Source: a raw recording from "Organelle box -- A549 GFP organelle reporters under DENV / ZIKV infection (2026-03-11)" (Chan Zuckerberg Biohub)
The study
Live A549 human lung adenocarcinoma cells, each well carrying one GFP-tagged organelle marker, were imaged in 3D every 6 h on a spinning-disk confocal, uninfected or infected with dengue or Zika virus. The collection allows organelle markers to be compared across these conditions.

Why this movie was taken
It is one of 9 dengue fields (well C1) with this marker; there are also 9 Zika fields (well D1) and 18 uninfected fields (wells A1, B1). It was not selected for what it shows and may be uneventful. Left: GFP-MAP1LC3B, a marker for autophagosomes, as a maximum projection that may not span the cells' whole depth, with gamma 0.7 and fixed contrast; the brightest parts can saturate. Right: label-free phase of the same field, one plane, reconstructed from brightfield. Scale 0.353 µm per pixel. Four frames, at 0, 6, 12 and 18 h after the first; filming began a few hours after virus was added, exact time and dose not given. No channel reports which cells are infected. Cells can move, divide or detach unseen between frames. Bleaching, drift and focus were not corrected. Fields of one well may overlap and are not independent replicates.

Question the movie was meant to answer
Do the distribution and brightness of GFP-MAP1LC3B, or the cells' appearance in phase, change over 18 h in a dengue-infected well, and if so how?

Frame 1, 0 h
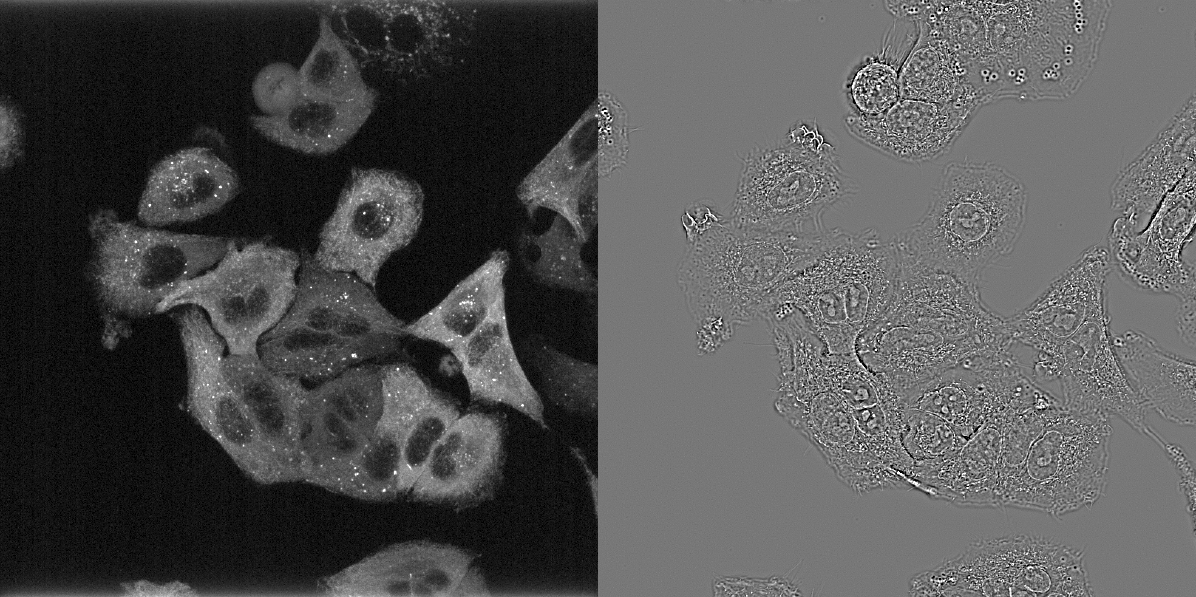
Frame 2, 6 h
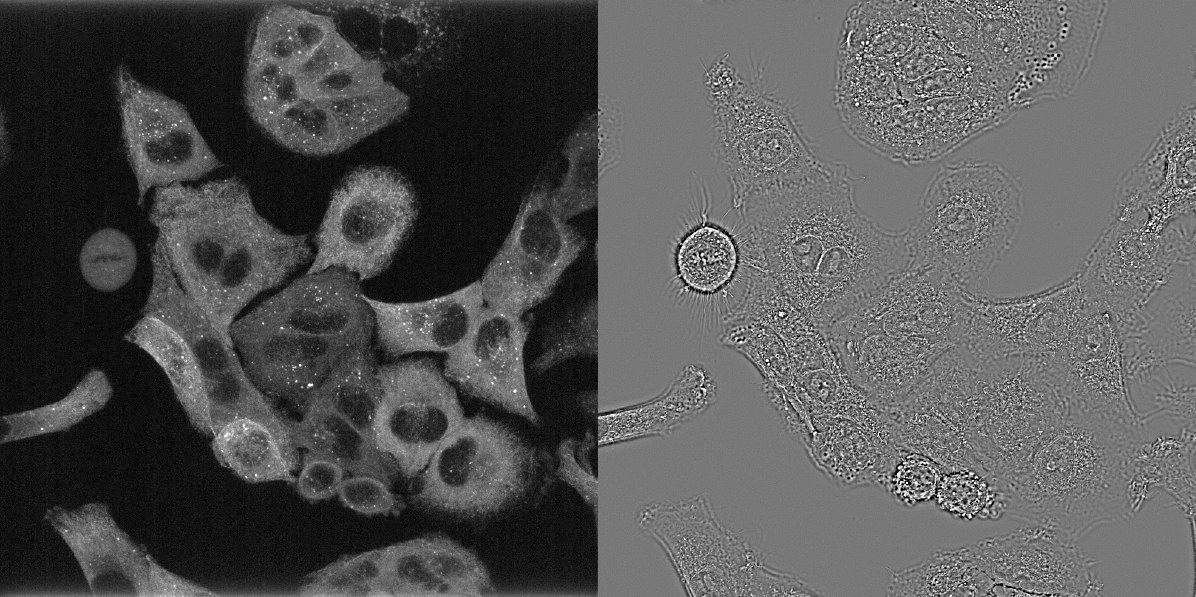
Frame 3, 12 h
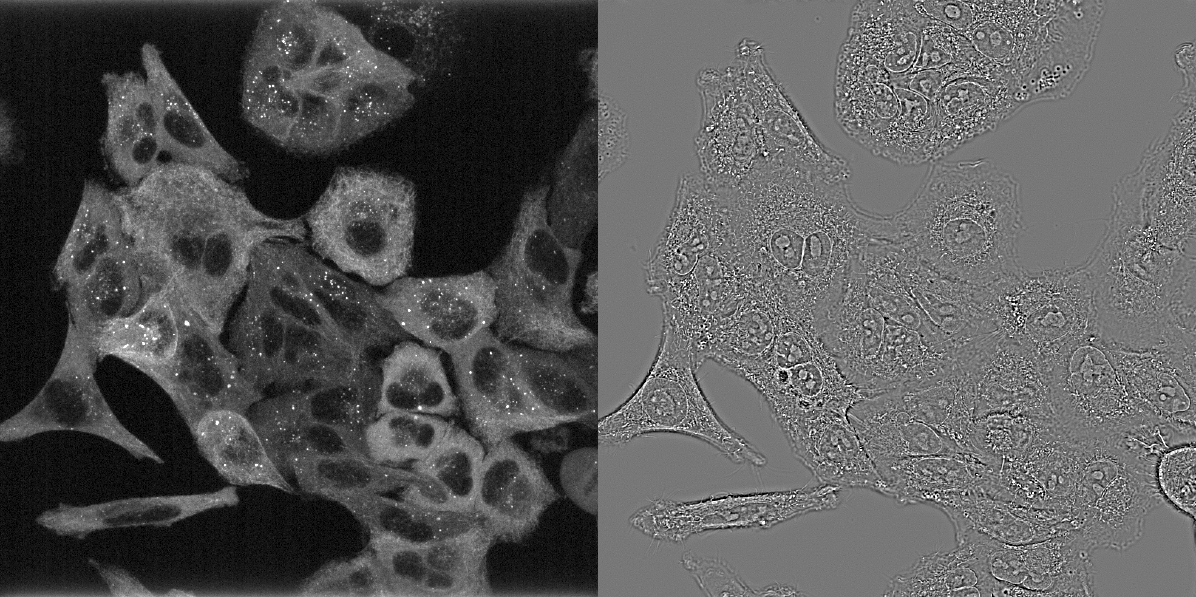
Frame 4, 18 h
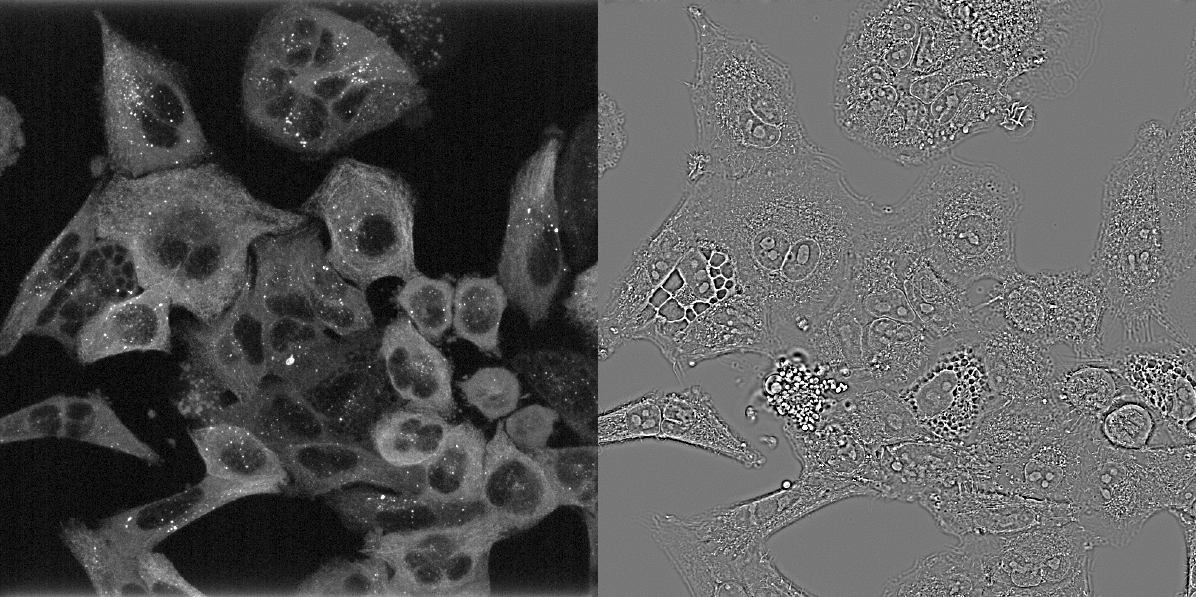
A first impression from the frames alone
A strongly punctate, probably newly divided cell becomes filled with large LC3-negative vacuoles within 6 h. Seen: at 12 h two adjoining cells with many LC3 puncta lie where a metaphase cell was at 6 h. At 18 h a cell there holds a honeycomb of clear vacuoles, up to about 9 µm in the notes, that exclude LC3 and have no bright LC3 rim. Known: vacuoles of this size can come from dilated ER (paraptosis-like, as reported for Zika), swollen endolysosomes (PIKfyve failure) or macropinosomes. LC3 can also be conjugated to stressed endolysosomal membranes, so the missing rim is informative but does not exclude that origin. Inference: the puncta may mark stress before vacuolation, or merely recovery of autophagy after mitosis. Either way the vacuoles do not look like enlarged autophagosomes. Lineage is inferred across 6 h gaps.

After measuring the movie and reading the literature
Late giant vacuoles in a dengue-exposed well
In a dengue-exposed well, five lung cancer cells in three fields showed clusters of clear bubbles at the last time point only, and none were seen in two uninfected fields; in the clearest cell the bubbles exclude the autophagy marker LC3 and have no strong LC3 coat.

What could not be tested comes first. Nothing reports infection, the ER or lysosomes; there is no z-stack; only 2 of 18 uninfected fields were opened; all dengue fields come from one well. Cause and compartment are inferred.

The vacuolated cell is real. At 18 h a cell at the left edge holds about 14 clear compartments around an intact-looking nucleus; seven measured 3.6-8.0 µm across. The same place at 12 h is ordinary granular cytoplasm. In this one cell GFP-LC3 is excluded from all three measured lumens (6.4-7.5 against about 17 in cytoplasm). No strong coat is seen, although an LC3-coated arc is visible in a Zika field. But two wall points reach 26-29 beside 17-21, and puncta touch some lumens, so a weak or patchy coat remains possible. Maximum projection and reduced scale could hide a thin rim and fill small lumens with signal from above or below. They could not create the honeycomb, which appears in both phase and GFP.

The event is not solitary: 5 cells in 3 of 3 dengue fields, all at 18 h only, and 0 in 2 of 2 uninfected fields. That control is small: by field, p = 0.1. Two of the five have much smaller lumens, and the DENV_2 cell lacks matching GFP holes, so LC3 exclusion is not shown for all. The Zika field has GFP holes in a bright cell but no phase honeycomb.

The link to puncta and mitosis is weak but not refuted. The two presumed daughters were richer in puncta than the field mean at 12 h, yet a more punctate neighbour and the presumed sister did not vacuolate. By eye, and unmeasured, the places that later vacuolate in DENV_2 and DENV_6 also held puncta at 6-12 h, while the centre cell of DENV_0 had few. Puncta are common in cells that do not vacuolate. The DENV_6 precursor looked interphase in its earlier frames, so a mitosis caught on film is not a general prelude.

Best explanation: a late, virus-associated vacuolating effect in a few cells, about 65%. ER-derived vacuolation is established for Zika, and dengue vacuolates blood monocytes (nearest opened paper). ER is my first choice, but LC3-negative vacuoles can be endolysosomal, so LC3 cannot decide. What may be new is the live timing in A549 and LC3 exclusion in one cell. The record reports no result. Next: blind counts in all 36 fields and in the LAMP1 wells.

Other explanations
1. Swollen endolysosomes (PIKfyve-like failure, ion or osmotic stress), about 30% as compartment. For: large LC3-negative, LAMP-1-positive vacuoles are known after hypotonic stress (PMC11599563). Against: no such treatment is recorded. Untested.
2. Macropinosome or methuosis-type vacuoles, about 10% as compartment. Drug-induced in A549 (PMC9267113, abstract only). Untested.
3. Infection-independent stress, crowding or a local well effect, about 30% as cause. For: single well; dengue fields are more crowded at 18 h; dying cells present. Against: 0 of 2 uninfected fields to 18 h.
4. Giant autophagosomes, about 7% as compartment. Against: no strong coat, though an LC3 arc is visible elsewhere. For: two wall points at 26-29 and puncta touching lumens.
5. Optical, focus or splice artefact, under 3% for the index cell, where phase and GFP agree in position. Higher, perhaps 10%, for a false absence at earlier times or in controls, since phase is one plane.
6. The vacuolated cell moved in from elsewhere, about 20%. Neighbour arrangement is preserved from 12 to 18 h, but the gap is 6 h.

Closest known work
Nearest opened: PMC8121593 (passages): dengue coculture vacuolates blood monocytes, 82.5% against 24.1% in mock at 24 h, linked to TNF-alpha. Same: dengue and vacuoles. Differs: blood cells, stained smears; ER origin only speculated. 
PMC9555206 (passages opened): 217 of 247 Zika-infected neural progenitors vacuolated. Differs: virus, cells, high frequency.
PMC7508361 (passages opened): Zika vacuolation of myoblasts at 48 h, called paraptosis. Differs: virus, cells.
PMC6971992 (passages opened): review of ER-derived vacuoles in Zika infection.
Monel et al. 2017 EMBO J (PMC5470047): tried, not openable; known through the papers above. Zika vacuolation and paraptosis-like death in HeLa cells, fibroblasts and astrocytes.
PMC11599563 (passages opened): LC3-negative, LAMP-1-positive vacuoles after hypotonic stress; no virus.
PMC11496782 (passages opened): label-free live imaging of Japanese encephalitis virus in Vero cells shows convoluted membranes; no giant vacuoles in the passages read.
PMC9267113 (abstract only): drug-induced methuosis in A549.
Left as new: live timing (between 12 and 18 h of filming) in a dengue-exposed A549 well, and LC3 exclusion in one measured cell.

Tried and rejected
Loose puncta threshold caught noise, about 65/1000 µm2 everywhere; stricter thresholds used. Local phase standard deviation also fired on rounded or dying cells. Clustered lumens found the DENV_0 cells but only barely the DENV_2 cell (1 hit), so its zeros in controls depend on eye inspection too, which was not blind. First automatic outlining caught 3 of about 14 lumens. Whole-field puncta density does not rise with dengue (DENV_0 14.2-16.5; uninfected 7.6-18.3). GFP loss in vacuolated cells dropped: the median includes lumens. An unopened folder (other8) was not used. Corrected on review: 'walls never above cytoplasm' and 'puncta do not repeat as precursors' were too strong.

